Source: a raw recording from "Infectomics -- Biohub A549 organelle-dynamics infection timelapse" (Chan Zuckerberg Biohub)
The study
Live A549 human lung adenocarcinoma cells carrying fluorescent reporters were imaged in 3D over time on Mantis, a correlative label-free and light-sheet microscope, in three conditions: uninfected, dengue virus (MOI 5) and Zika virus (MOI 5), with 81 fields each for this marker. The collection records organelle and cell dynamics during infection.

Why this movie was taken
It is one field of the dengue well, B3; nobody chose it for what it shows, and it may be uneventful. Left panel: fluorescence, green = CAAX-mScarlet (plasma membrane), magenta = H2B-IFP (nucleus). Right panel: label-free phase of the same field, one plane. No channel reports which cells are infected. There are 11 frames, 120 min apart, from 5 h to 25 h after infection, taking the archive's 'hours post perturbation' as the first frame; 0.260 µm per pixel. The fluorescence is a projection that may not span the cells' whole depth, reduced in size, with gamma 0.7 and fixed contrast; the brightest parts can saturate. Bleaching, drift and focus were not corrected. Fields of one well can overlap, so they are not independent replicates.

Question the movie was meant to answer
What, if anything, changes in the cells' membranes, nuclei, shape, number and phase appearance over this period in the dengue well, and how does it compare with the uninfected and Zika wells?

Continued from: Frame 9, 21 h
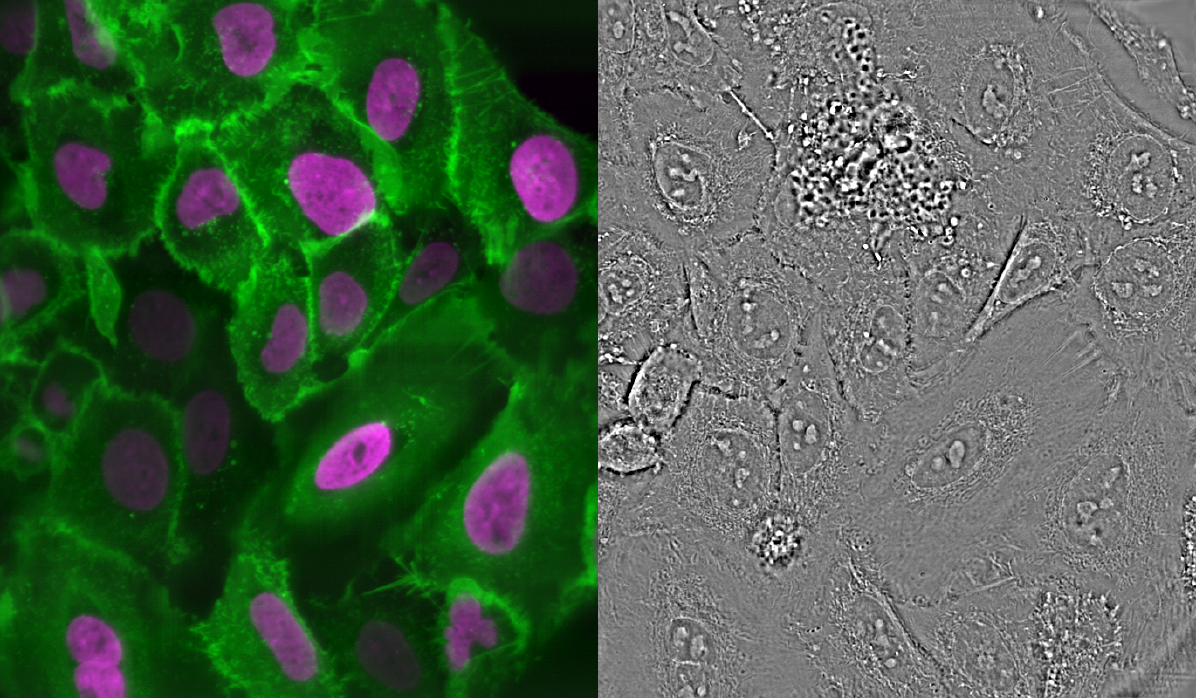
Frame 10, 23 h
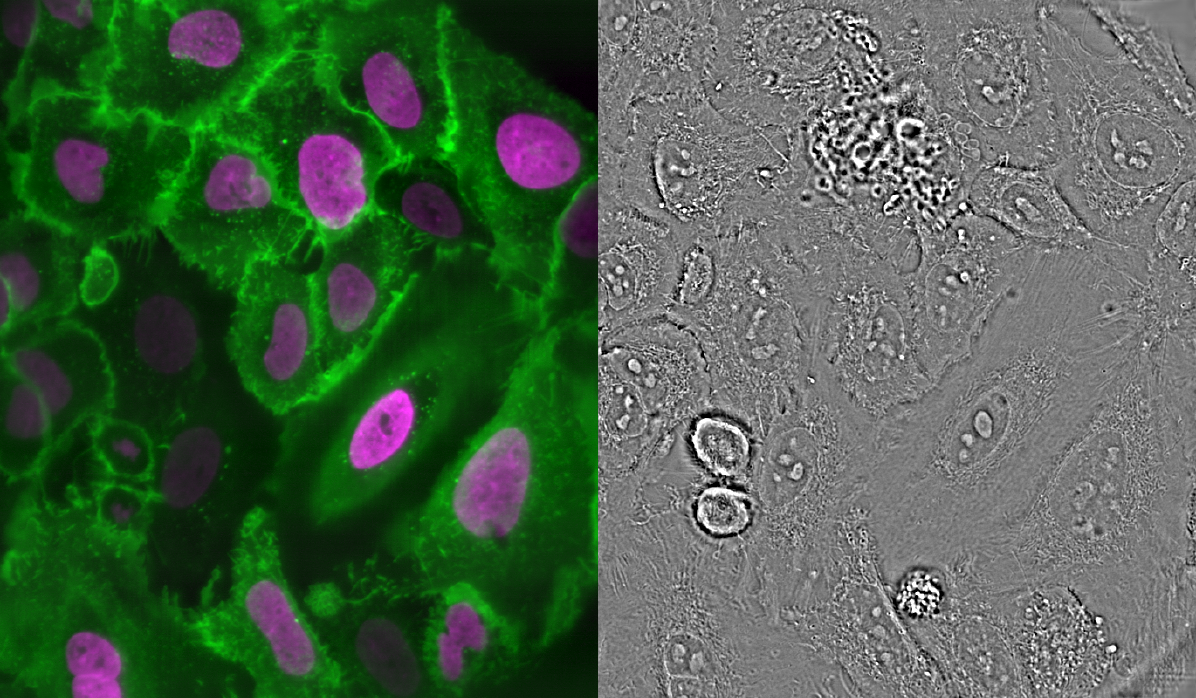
The monolayer is still dividing late in the series. At the left edge, the two small refractile cells have apparently flattened, leaving two larger, open nuclei with a membrane line between them, which supports the division proposed at 21 h. Just to their right, the dim flat cell has been replaced by two touching, rounded cells with small, compact chromatin masses, most simply new daughters just after cytokinesis. Any infection present has not stopped these cells from cycling.

The old apoptotic body has left that dividing cell's border and now sits farther down as a compact sphere, so it was probably only adherent and may have been released as its host rounded; this argues against engulfment.

The dead granular cell's debris has coarsened into fewer, larger vesicles over the surviving neighbour, whose nucleus is now indented where membrane signal overlaps it. A few pale, thin-walled vacuoles have appeared beside the cluster, within the neighbour's own border. They look unlike the refractile debris and suggest that this living cell is starting to vacuolate, though uptake of debris could also produce them. The lobed-nucleus cell remains granular but attached, so its suspected death has not progressed. No general cytopathic effect is visible.

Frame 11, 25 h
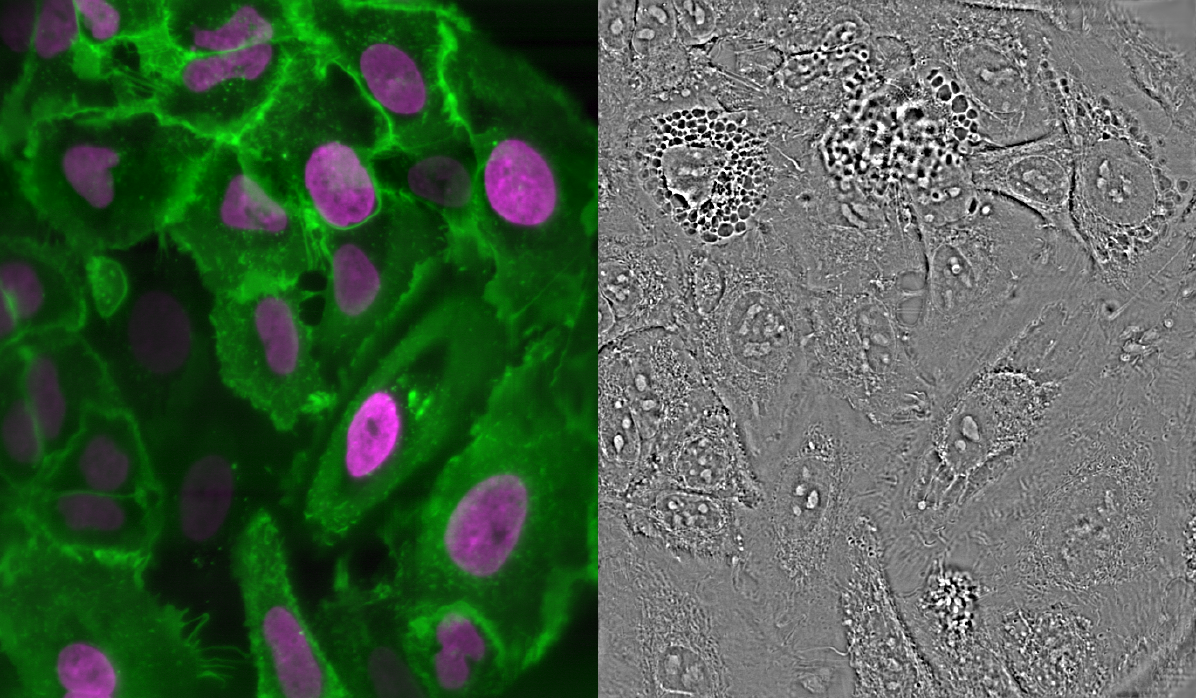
Several cells have become heavily vacuolated, the first clear change shared by multiple cells. In phase, the cell with the indented nucleus at the upper left now packs tightly apposed vacuoles, mostly 2 to 3 µm across, around that nucleus, a region that was only finely granular at 23 h. In the bright-nucleus cell beneath the old debris, the pale vacuoles of 23 h have grown into a foamy rim, and its neighbour to the right has vacuoles around its nucleus. Part of the cluster above the survivor is therefore probably its own vacuolation.

CAAX-mScarlet does not outline most vacuoles, so they may be swollen ER or endosomes poor in this marker. Zika is known to cause cytoplasmic vacuolation with ER changes in human myoblasts (PMC7508361), and dengue exposure vacuolates blood monocytes (PMC8121593); osmotic or imaging stress, or lipid overload, remain possible here. The affected nuclei stay intact.

Division goes on beside them. At the top, two elongated nuclei with a membrane line between them replace one, together carrying about its H2B signal, so a new pair of daughters is likely. The rounded pair has flattened into adjoining nucleated cells, supporting their division. CAAX-rich clumps have formed beside the brightest nucleus, perhaps endosomal. No marker shows that dengue caused the vacuoles.

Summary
A549 cells crawl, divide and seal gaps while any dengue cycle runs unseen beneath. CAAX-mScarlet follows their plasma membrane, H2B-IFP their chromatin, and phase their nucleoli and vacuoles. From 5 to 15 h the cells closed most gaps and most kept smooth nuclei with distinct nucleoli; one body was already apoptotic at 5 h. A large granular cell migrated and flattened, its full nucleus came into the imaged depth by 9 h, and its vacuole shrank from about 13 to 6 µm. By 17 h its nucleus had gone and its territory was bare, so it probably died, and neighbours spread into the space. Paired nuclei at 7, 17 and 21–25 h point to continuing division. One cell at 17 h showed a spray of condensed, chromosome-like H2B and was followed by a multi-lobed nucleus. Pale vacuoles appeared beside the old debris at 23 h, and by 25 h at least three cells held abundant vacuoles around intact nuclei, while most others stayed flat and adherent.

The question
This movie answers partly. Membranes and shapes changed mainly through migration, spreading and division. Approximate nuclear counts stayed near 25 (20–27) despite divisions, but one probable death (17 h) and migration through the field prevent a growth rate. The clearest late change was vacuolation in phase (23–25 h), in a minority of cells. The H2B signal faded, but it also faded in uninfected fields, so bleaching is likelier than infection.
Compared by eye, a second dengue field also gained networks of vacuoles at 23–25 h and lost a cell at about 21 h. None of three uninfected fields showed such foamy or networked vacuolation by 25 h, although one cell there grew a single large vacuole, and their approximate nuclear counts rose (16 to 25, 17 to 23, and 13 to about 30). In one Zika field perinuclear vacuolation was obvious by 21 h, in more cells, with several dying cells by 25 h. The order Zika, then dengue, then uninfected fits infection, but few fields were compared, starting densities differed, and infected cells are unmarked.

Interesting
1. The vacuolated cells cluster around the probable death site. Debris uptake, local viral spread or shared stress could explain this; I am confident of the vacuoles, but not of the link, and the second dengue field's main vacuolated cell lay away from its own death site. Most lack a CAAX outline, so ER, endosomal and lipid origins remain open. Test with ER, LAMP1 and lipid markers plus dengue NS3 or dsRNA staining, and count distances from deaths in all wells.

2. The granular cell's vacuole shrank between 5 and 15 h, before the cell was lost. Fluid export, membrane fusion or failing homeostasis might be involved. The shrinkage is fairly certain, as the outline stayed sharp; a causal link to death is a guess. Test with volumetric imaging, a fluid-phase dye and a death reporter across many such cells.

3. Two nuclei divided by a membrane at 7 h lie pressed together in one lower-left cell from 9 to 25 h. Failed cytokinesis or fusion could produce it. Twin nuclei also occur in uninfected fields, so dengue need not be involved. Test with 3D lamin staining, DNA content and faster imaging.

